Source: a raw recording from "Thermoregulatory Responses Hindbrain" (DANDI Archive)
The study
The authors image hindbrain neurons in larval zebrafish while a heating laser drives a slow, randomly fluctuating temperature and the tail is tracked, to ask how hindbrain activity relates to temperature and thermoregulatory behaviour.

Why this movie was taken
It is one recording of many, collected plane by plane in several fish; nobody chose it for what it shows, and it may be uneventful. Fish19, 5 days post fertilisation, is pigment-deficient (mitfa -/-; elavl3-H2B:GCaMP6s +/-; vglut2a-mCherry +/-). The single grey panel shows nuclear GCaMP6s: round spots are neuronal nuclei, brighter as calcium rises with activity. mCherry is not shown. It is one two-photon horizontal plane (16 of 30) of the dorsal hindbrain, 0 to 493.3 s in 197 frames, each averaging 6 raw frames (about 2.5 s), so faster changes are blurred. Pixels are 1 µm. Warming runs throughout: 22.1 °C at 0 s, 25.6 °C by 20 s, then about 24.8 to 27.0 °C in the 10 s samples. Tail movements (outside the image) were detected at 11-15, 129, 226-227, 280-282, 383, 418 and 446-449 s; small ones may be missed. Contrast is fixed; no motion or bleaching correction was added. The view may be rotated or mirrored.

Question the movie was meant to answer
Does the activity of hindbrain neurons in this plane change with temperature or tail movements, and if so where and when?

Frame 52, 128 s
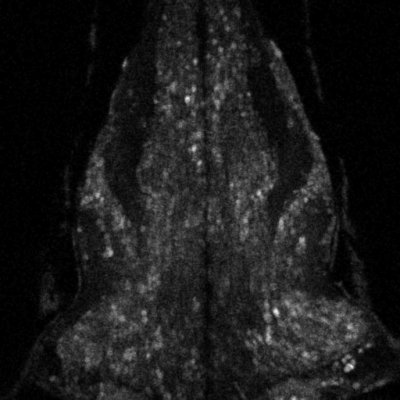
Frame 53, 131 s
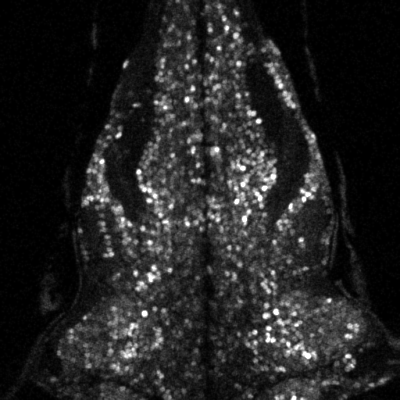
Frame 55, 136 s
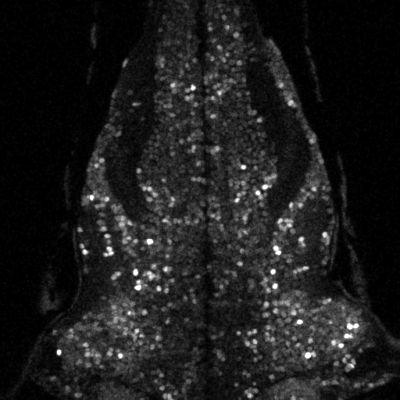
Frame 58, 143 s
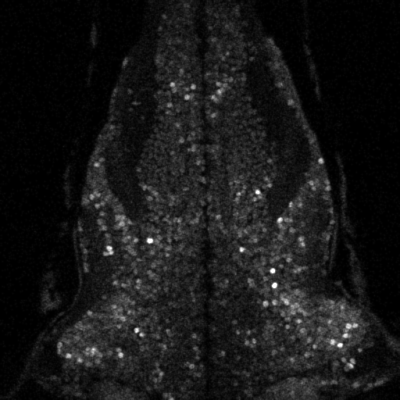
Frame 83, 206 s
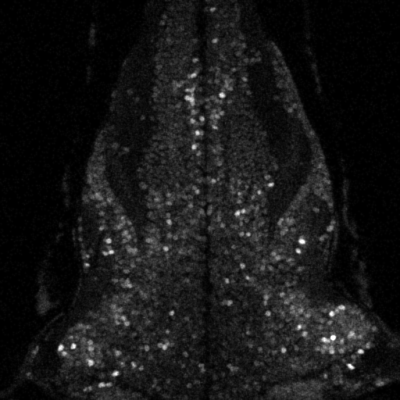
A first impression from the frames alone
Slow paramedian build-up precedes swims, and incomplete reset is followed by an earlier next swim. Seen: the paramedian and midline cells build up over tens of seconds before the swims at 129, 226, 280, 383 and 446 s. They lose most signal after strong swims but only about a third after the weak swims at 383 and 418 s (notes). From the tail record, gaps after strong swims were about 114, 97, 53 and 101 s. Gaps after the two weak swims were about 35 and 28 s. Inference: these cells may carry a slowly accumulating state that swimming discharges, so a partial discharge leaves the next swim closer, as in a relaxation oscillator. The notes proposed a reset but did not link its depth to the next interval. There are only six intervals, both short ones come late, and temperature and focus also vary, so chance is a real possibility.

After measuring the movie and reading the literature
Some hindbrain cells brighten before swims
In one young zebrafish, a group of cells beside the hindbrain midline was brighter than usual before five of six swims and dimmed after the stronger ones, but the idea that incomplete dimming brings the next swim sooner rests on six intervals and failed in all four other fish where it could be tested.

The first reader proposed that paired cells near the hindbrain midline charge up between swims, that swims discharge them, and that a partial discharge leaves the next swim closer. What fails comes first: the residual-gap relation appeared in 0 of 4 other testable fish, and the build-up in 0 of 5; no causal test is possible with these files.

The build-up is present in this recording in a weaker form. Thirty-one nuclei, chosen by location and resting brightness, were on average brighter 3-11 s before 5 of 6 swims. No circular shift of the trace did as well, and the effect survives removal of x/y drift, temperature, elapsed time and activity elsewhere. It is carried by few cells, 25 of 946, about half of them outside the paramedian groups. It is stronger on the left than the right, and there is no steady ramp before 418 or 446 s.

The discharge is partly right. The group mean fell by 17-34% after the five stronger swims, by 6% after 383 s, and rose by 14% after 418 s. The reader's sizes were too large, though the ranking holds. The number of individual dropping cells is not above chance.

The third link is numerically striking but fragile. Over six intervals, higher residual went with a shorter gap (rho -0.71 to -0.94), and the last low residual was followed by at least 44 swim-free seconds. But intervals shortened and residual rose through the recording; controlling for order removes the relation in two of three windows. The lobes give -0.77, and the right-hand medial group only -0.14.

Could the processing have made this? Averaging six raw frames and slow nuclear GCaMP decay blur a signal over seconds; decay smears forward, so it can inflate the post-swim residual but not make a rise 3-11 s before a swim. One-frame notches at strong swims coincide with smear and up to 1.9 px displacement. A single plane cannot exclude axial movement, and small tail movements may have been missed.

The paper citing this dandiset, PMC10310322, maps medial hindbrain swim-start neurons; passages I read report no such build-up or reset. The nearest result opened is ramp-to-threshold activity before spontaneous saccades in larval zebrafish hindbrain (PMC8260785). What remains is a similar rise before swims in one fish. Readiness, arousal and any role in timing swims are inference.

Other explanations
1) Shared slow trend, about 50% for the interval part: intervals shorten and the medial level rises through the recording. For: residual follows order at rho 1.0, gap -0.83; lobes give -0.77. Against: 8-14 s window keeps partial -0.90, and the low residual after 449 s breaks the trend.
2) Overlap: with gaps of 28-35 s the 'residual' window nears the next build-up; the 12-24 s window after 418 s ends about 4 s before the next swim. For: the earliest window (6-10 s) is weakest, p 0.076. Against: 8-14 s gives -0.94.
3) Chance from six intervals, several windows and a post hoc idea: about 25% for the interval part.
4) Focus or motion, about 10%: swims shift the image up to 1.9 px and ROI level correlates with y displacement (-0.36). Explains one-frame notches; the build-up survives x/y removal (0.89). Axial shift is not directly measurable here.
5) Temperature: not supported (AUC 0.40), within 10 s samples.
6) Eye-position integrator: unlikely, left and right are positively correlated (r 0.56); eyes not in this record.
7) Undetected small tail movements before the listed swims: not testable from these files; the caption warns of missed ones.

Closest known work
PMC8260785 (opened in passages): nearest. Larval zebrafish hindbrain cells rise for seconds before spontaneous saccades, predict their timing, and ablation delays them. Same: hindbrain, self-generated movement, rise over seconds. Differs: eye movements, direction-selective cells, consistent level at onset, many fish. Left as new: only the same kind of rise before swims, in one fish, and an unreplicated residual-gap correlation.
PMC10310322 (opened in passages): source data; medial hindbrain swim-start neurons.
PMC12151342 (opened in part): same lab; behavioural swim-history effects within about a second.
PMC6134141 (one passage): hindbrain activity with visually driven swimming.
PMC6292811 (abstract only): tadpole reticulospinal build-up before touch-evoked swims.
From memory, searched for and not found: dorsal-medulla self-location integrator and heat-evoked cerebellar ramping in zebrafish; either may be closer.

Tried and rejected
Steady ramp in every interval: not seen before 418 or 446 s. Fixed threshold at 1.25: mixed, 4 of 5 non-swim high epochs ended 3-11 s before a swim, but only 4 of 6 swims had one. Temperature and x/y drift as drivers. Eye integrator or left-right alternation. Count of drop cells: not above chance. Swim size and pre-swim level as predictors of the next gap: rho 0.54 and 0.43, weaker than residual. Replication: 0 of 4 (residual-gap) and 0 of 5 (build-up).

